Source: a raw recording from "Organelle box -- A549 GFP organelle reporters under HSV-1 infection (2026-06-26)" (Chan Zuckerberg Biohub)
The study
Live A549 human lung adenocarcinoma cells, each well carrying one GFP-tagged organelle marker, are left uninfected or given mCherry-tagged herpes simplex virus 1 (HSV-1) at MOI 3 and filmed on a spinning-disk confocal.

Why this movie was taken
It is one of 32 infected fields (wells B3, C3) filmed with this marker, beside 9 uninfected fields (well A3), in a collection pairing organelle reporters with infection. Four panels show one field: top left, GFP-tagged SLC3A2 (plasma membrane marker), a maximum projection that may not span the cells' whole depth; top right, label-free phase, one plane; bottom left, the virus's mCherry, which fills infected cells, one plane; bottom right, Hoechst (DNA), one plane. There are 7 frames, at 0, 3, 6, 9, 12, 15 and 18 h after virus was added; 0.352 µm per pixel. Cells can move, divide or detach unseen between frames. Fluorescence is shown with gamma 0.7 and fixed contrast, and the brightest parts can saturate. Bleaching, drift and focus are not corrected. Fields of one well may overlap and are not independent replicates.

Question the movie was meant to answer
What, if anything, happens to the plasma membrane marker, cell shape, nuclei and viral mCherry signal over 18 h after HSV-1 is added?

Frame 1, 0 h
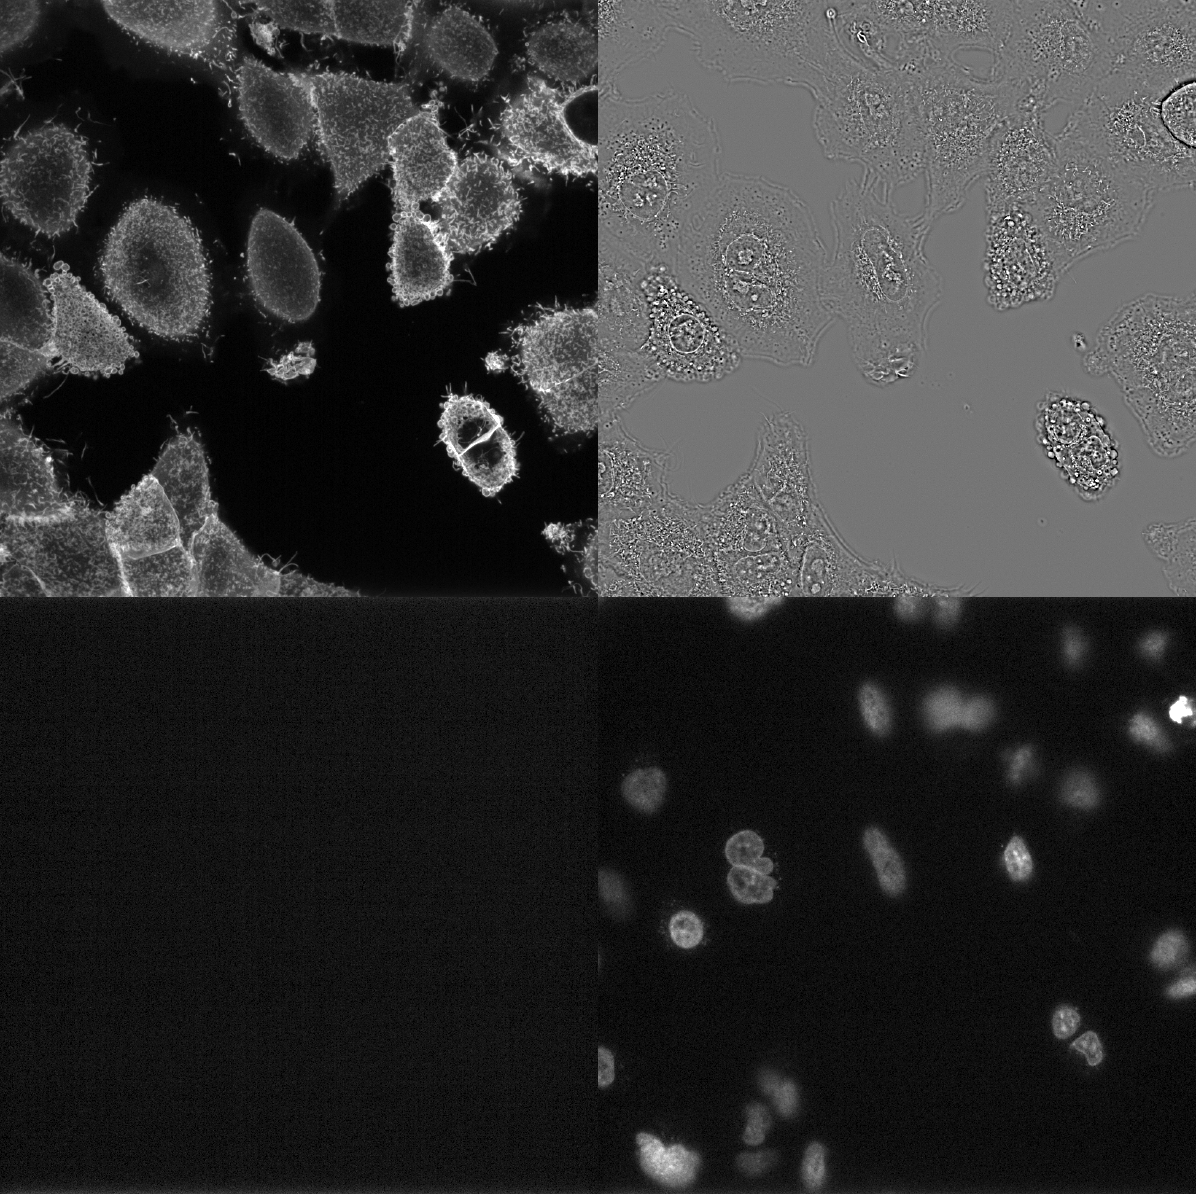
The system is a sparse layer of A549 lung epithelial cells whose surface is reported by GFP-tagged SLC3A2 (CD98 heavy chain). This glycoprotein partners with amino-acid transporters and associates with integrins, so it normally sits in the plasma membrane. HSV-1 enters through cell membranes, delivers its DNA to the nucleus and makes viral proteins. In other work, infection recruits CD98 heavy chain and β1 integrin to the nuclear membrane during capsid exit (PMC8146395), so both the marker's location and cell shape are worth following.

At 0 h no cell shows mCherry above background, as expected before viral genes have had time to be expressed. SLC3A2 marks short microvillus-like projections, fine fibres at free edges and brighter seams where neighbours' membranes meet. Most cells are well spread, and phase shows thin lamellae reaching beyond the GFP outlines; the projection probably misses this lowest membrane.

The culture is already heterogeneous. One compact pair shares a bright membrane partition between two nuclei, probably recently divided daughters. A few cells are granular and knobbly, and one cell has lobed nuclei with small satellite bodies. A very bright, compact DNA mass lies inside a refractile round cell cut by the field's edge, which may be in mitosis or dying. These features predate any visible viral effect.

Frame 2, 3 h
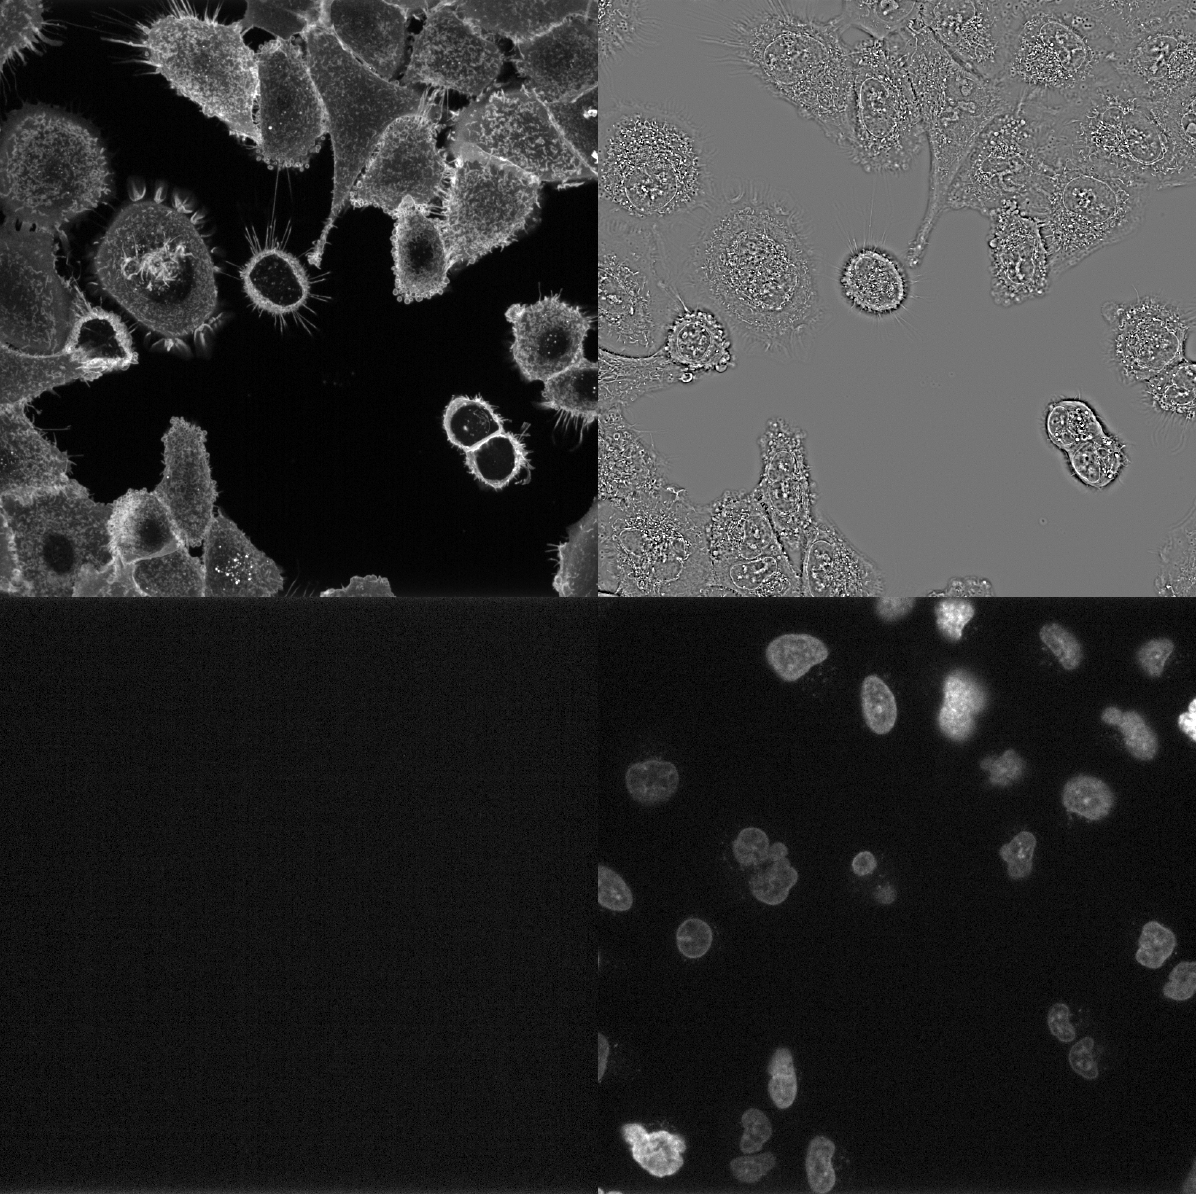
Several cells are pulling in their margins before any viral mCherry is detectable, and the area covered by cells falls from about 70% to 62% of the field. The isolated cell near the centre changes most. It loses its broad lamella and the ruffle at its far tip, and rounds up, leaving SLC3A2-rich spikes that are probably retraction fibres still anchored to the substrate. Its elongated nucleus now appears as two small DNA bodies, which may be lobes cut by the single plane or a fragmenting nucleus.

The neighbouring cell with lobed nuclei keeps its breadth but shows tufts at its edge and a new tangle of SLC3A2-rich folds over its nuclei, probably membrane gathered as its lamella withdrew. The compact pair rounds into two lobes, still sharing a bright partition. One cell low in the field gains bright puncta, possibly endosomes.

Retraction is not universal: many cells stay spread. Uninfected cells gain cover over the same 3 h (from 72–77% to 84–88% in three fields of one well), so ordinary motility is an unlikely cause and early infection, or something in the inoculum, a likelier one. Nuclei are also sharper, so a focal shift may explain some of the newly hollow outlines.

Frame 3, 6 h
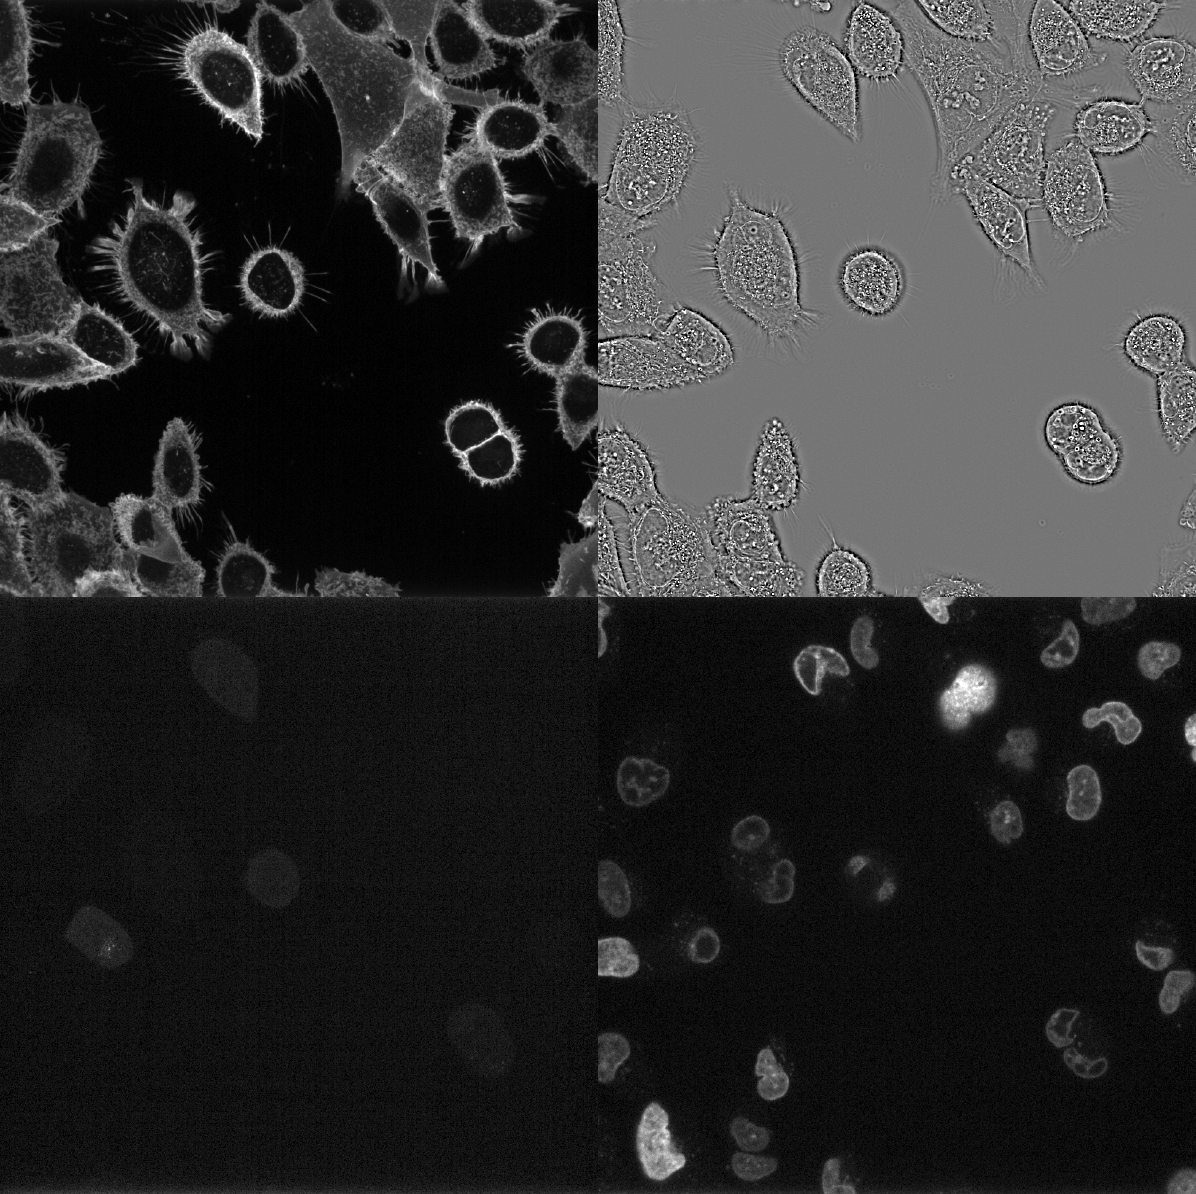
Viral gene expression is now detectable: mCherry faintly fills a few cells, including the upper teardrop-shaped cell, the isolated round cell, the compact pair and the formerly knobbly cell at the left. The knobbly cell and the pair already hold fine mCherry puncta. Hoechst shows DNA confined to a rim around a dark interior in about two fifths of the nuclei and in none of those in uninfected fields. Host chromatin has probably been pushed outward as viral replication compartments grow, as in other HSV-1-infected cells (PMC6832731).

Retraction has spread to many cells, including some without clear mCherry. The cell with lobed nuclei narrows, loses its SLC3A2-rich tangle and bristles with probable retraction fibres, while some upper cells stay flat. Cells now cover about 55% of the field, whereas uninfected cells at 6 h cover more than 90%, so the contraction belongs to the infected wells and probably begins before the reporter is bright enough to see. Viral expression also weakens the suggestion that the round cell's nucleus was fragmenting in death.

SLC3A2 remains mainly at cell surfaces, with no distinct nuclear-rim signal. Dark cell centres probably mean the projection misses the tops of thickening cells.

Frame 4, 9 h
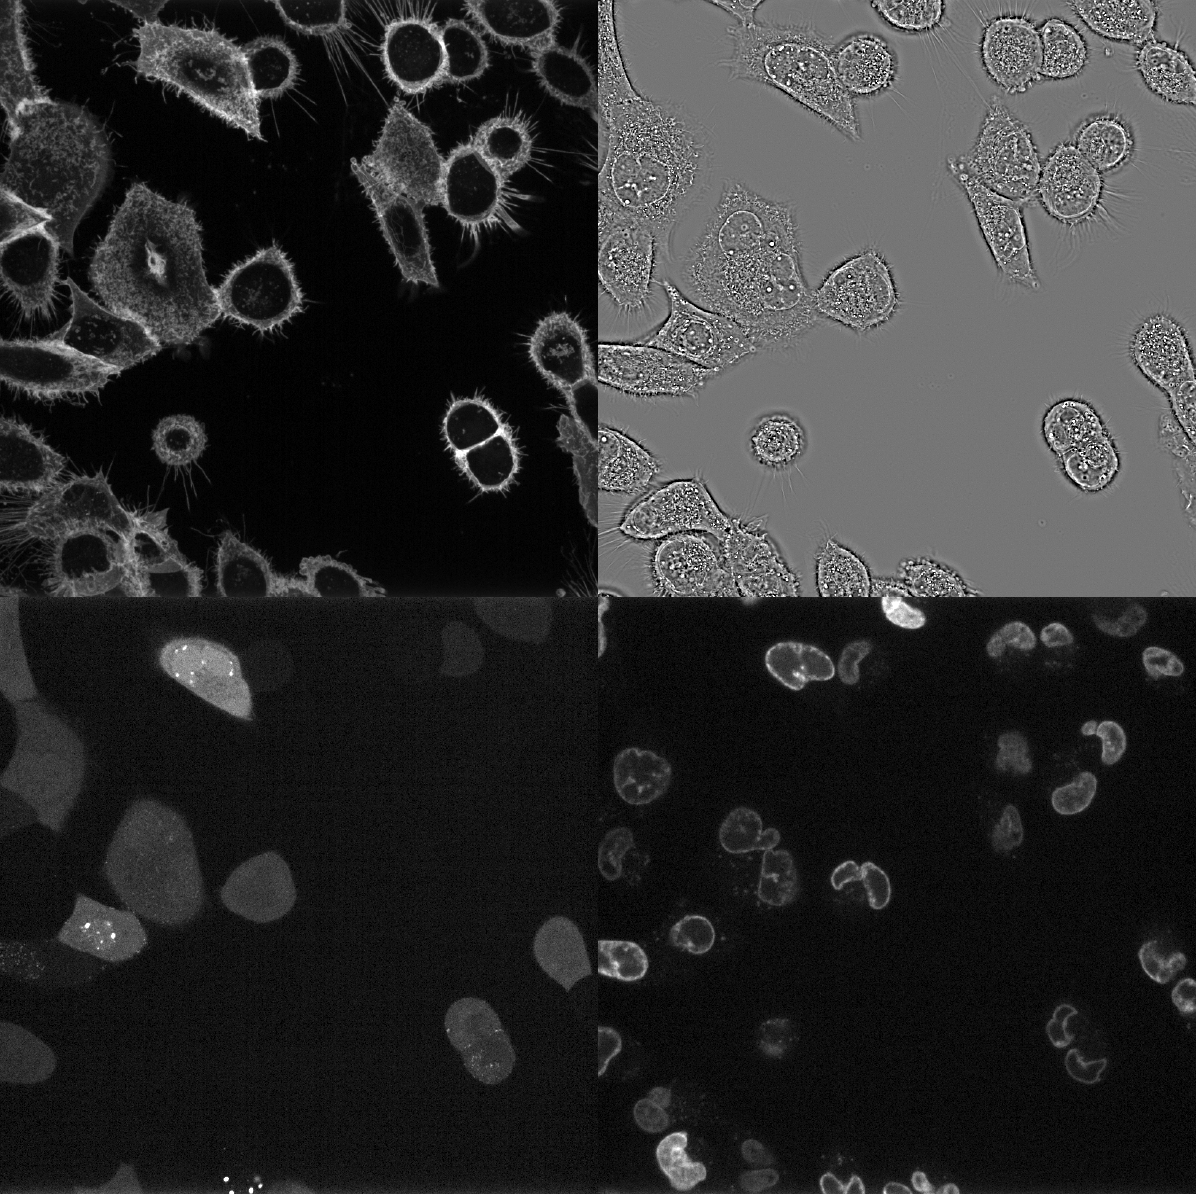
Viral gene expression is accelerating: mCherry brightens sharply in the teardrop-shaped and formerly knobbly cells and is now detectable over about half the nuclei, including those of the cell with lobed nuclei. The teardrop cell gains mCherry puncta and the knobbly cell's puncta grow brighter, over or beside their nuclei, possibly protein aggregates or sites of viral assembly. DNA stays confined to rims and crescents, now in more than half the nuclei, and several infected nuclei look larger and paler inside, supporting expanding replication compartments.

Retraction has partly reversed in cells expressing the virus. The lobed-nuclei cell broadens and loses its bristles, the teardrop and knobbly cells spread out, and the round cell enlarges to touch its neighbour. Meanwhile a spindle-shaped cell without clear mCherry rounds onto retraction fibres, and the broad upper cell no longer occupies its place. Rounding is therefore not permanent, and it can occur without visible mCherry; because the reporter may lag behind infection, this does not show that uninfected cells round.

SLC3A2 remains at surfaces without a clear nuclear rim, but gathers centrally in a few infected cells, either as surface folds or internal membrane near the nucleus. Its projected total has dropped to a little under 60% of the starting value, partly because contracted cells present less membrane to the projection, while it has risen in uninfected fields.

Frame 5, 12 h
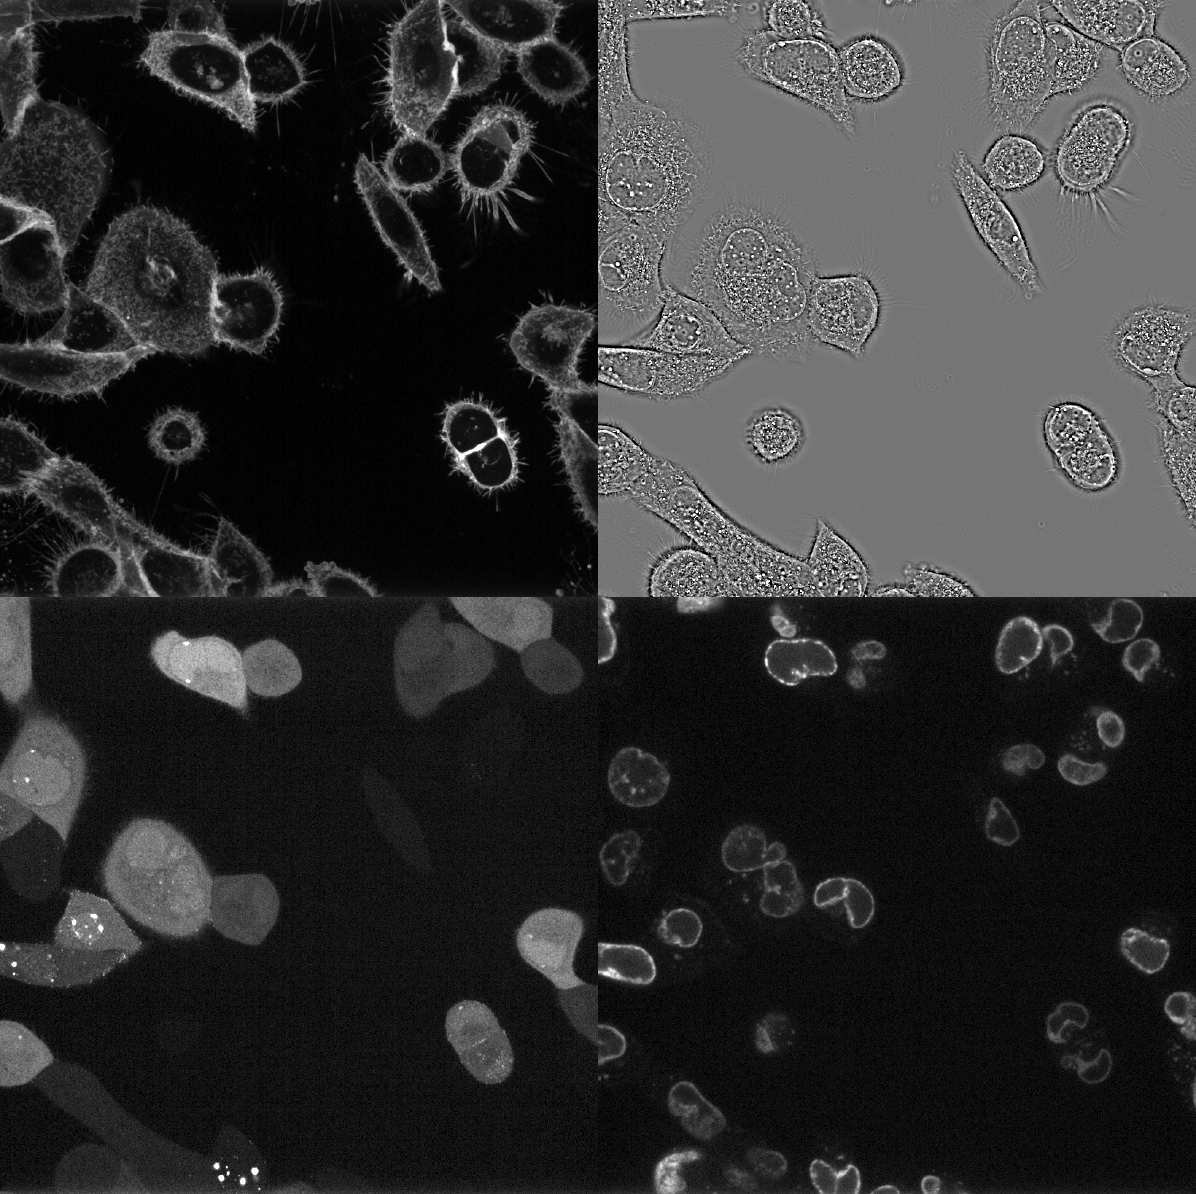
Infected cells are now deep in viral gene expression. mCherry rises in most positive cells and appears faintly in more, including a slender cell in the upper right cluster, so nearly nine in ten nuclei now lie under detectable signal. In the lobed-nuclei cell and a broad cell at the left, it exceeds the cytoplasmic level over the nuclei, so the tagged product probably accumulates there.

Puncta multiply over the formerly knobbly cell's nucleus and along its margin, enlarge in its elongated neighbour and line the compact pair's partition. They may be protein aggregates or virus reaching the surface. The teardrop cell shows fewer. Its two-lobed DNA outline becomes one large, beaded rim, consistent with further expansion of replication compartments.

Two upper-right round cells that only touched at 9 h now share one smooth outline, with two separate nuclei and an SLC3A2-lined sheet inside. One may lie over or push into the other, or they may be fusing. Shape varies among infected cells: an mCherry-positive pair nearby spreads, a neighbour with little signal rounds up, and the former spindle cell stays round.

SLC3A2 remains at surfaces and seams without a nuclear rim; its central fold in the lobed-nuclei cell loosens into a whorl. Its projected total is about half the starting value.

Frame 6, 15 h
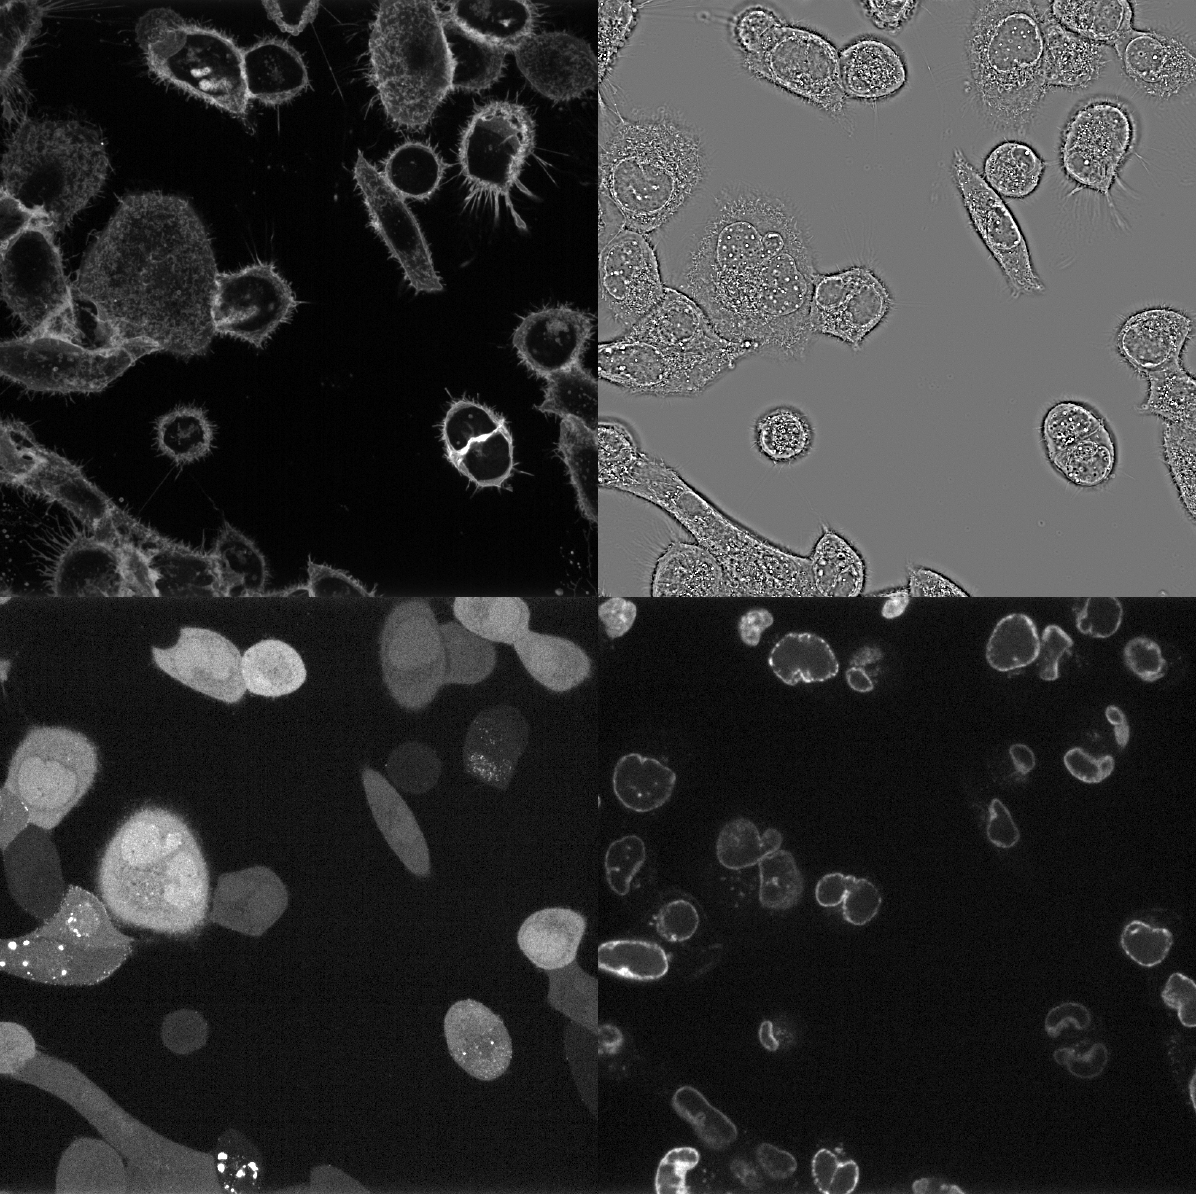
Infection has now reached the cells that lagged behind. mCherry climbs steeply in the slender upper-right cell and in the teardrop cell's round partner. It also becomes clear in rounded cells that had little or none: the small isolated one, the recently rounded upper-right cell and the two cells sharing one outline. These cells rounded before they showed clear mCherry, so rounding can precede detectable expression. The two cells under one outline carry a similar diffuse mCherry level with fine puncta at one end, yet an SLC3A2-lined fold still lies between their nuclei; fusion and close overlap both remain possible.

The lobed-nuclei cell brightens strongly, most of all in its nuclei, extending the nuclear accumulation. The elongated neighbour of the formerly knobbly cell gains mCherry but stays dimmer, with a sharp step along the SLC3A2-rich seam between them, so their cytoplasms have probably not mixed. A small round cell now indents one end of the teardrop cell.

SLC3A2 stays at surfaces, still without a nuclear rim, while its projected signal keeps falling. It drops even in the lobed-nuclei cell, which remains spread, so rounding alone does not explain the loss. This cell loses its whorl, the teardrop cell's central patches brighten and the compact pair's partition buckles and thickens, showing local membrane remodelling as well.

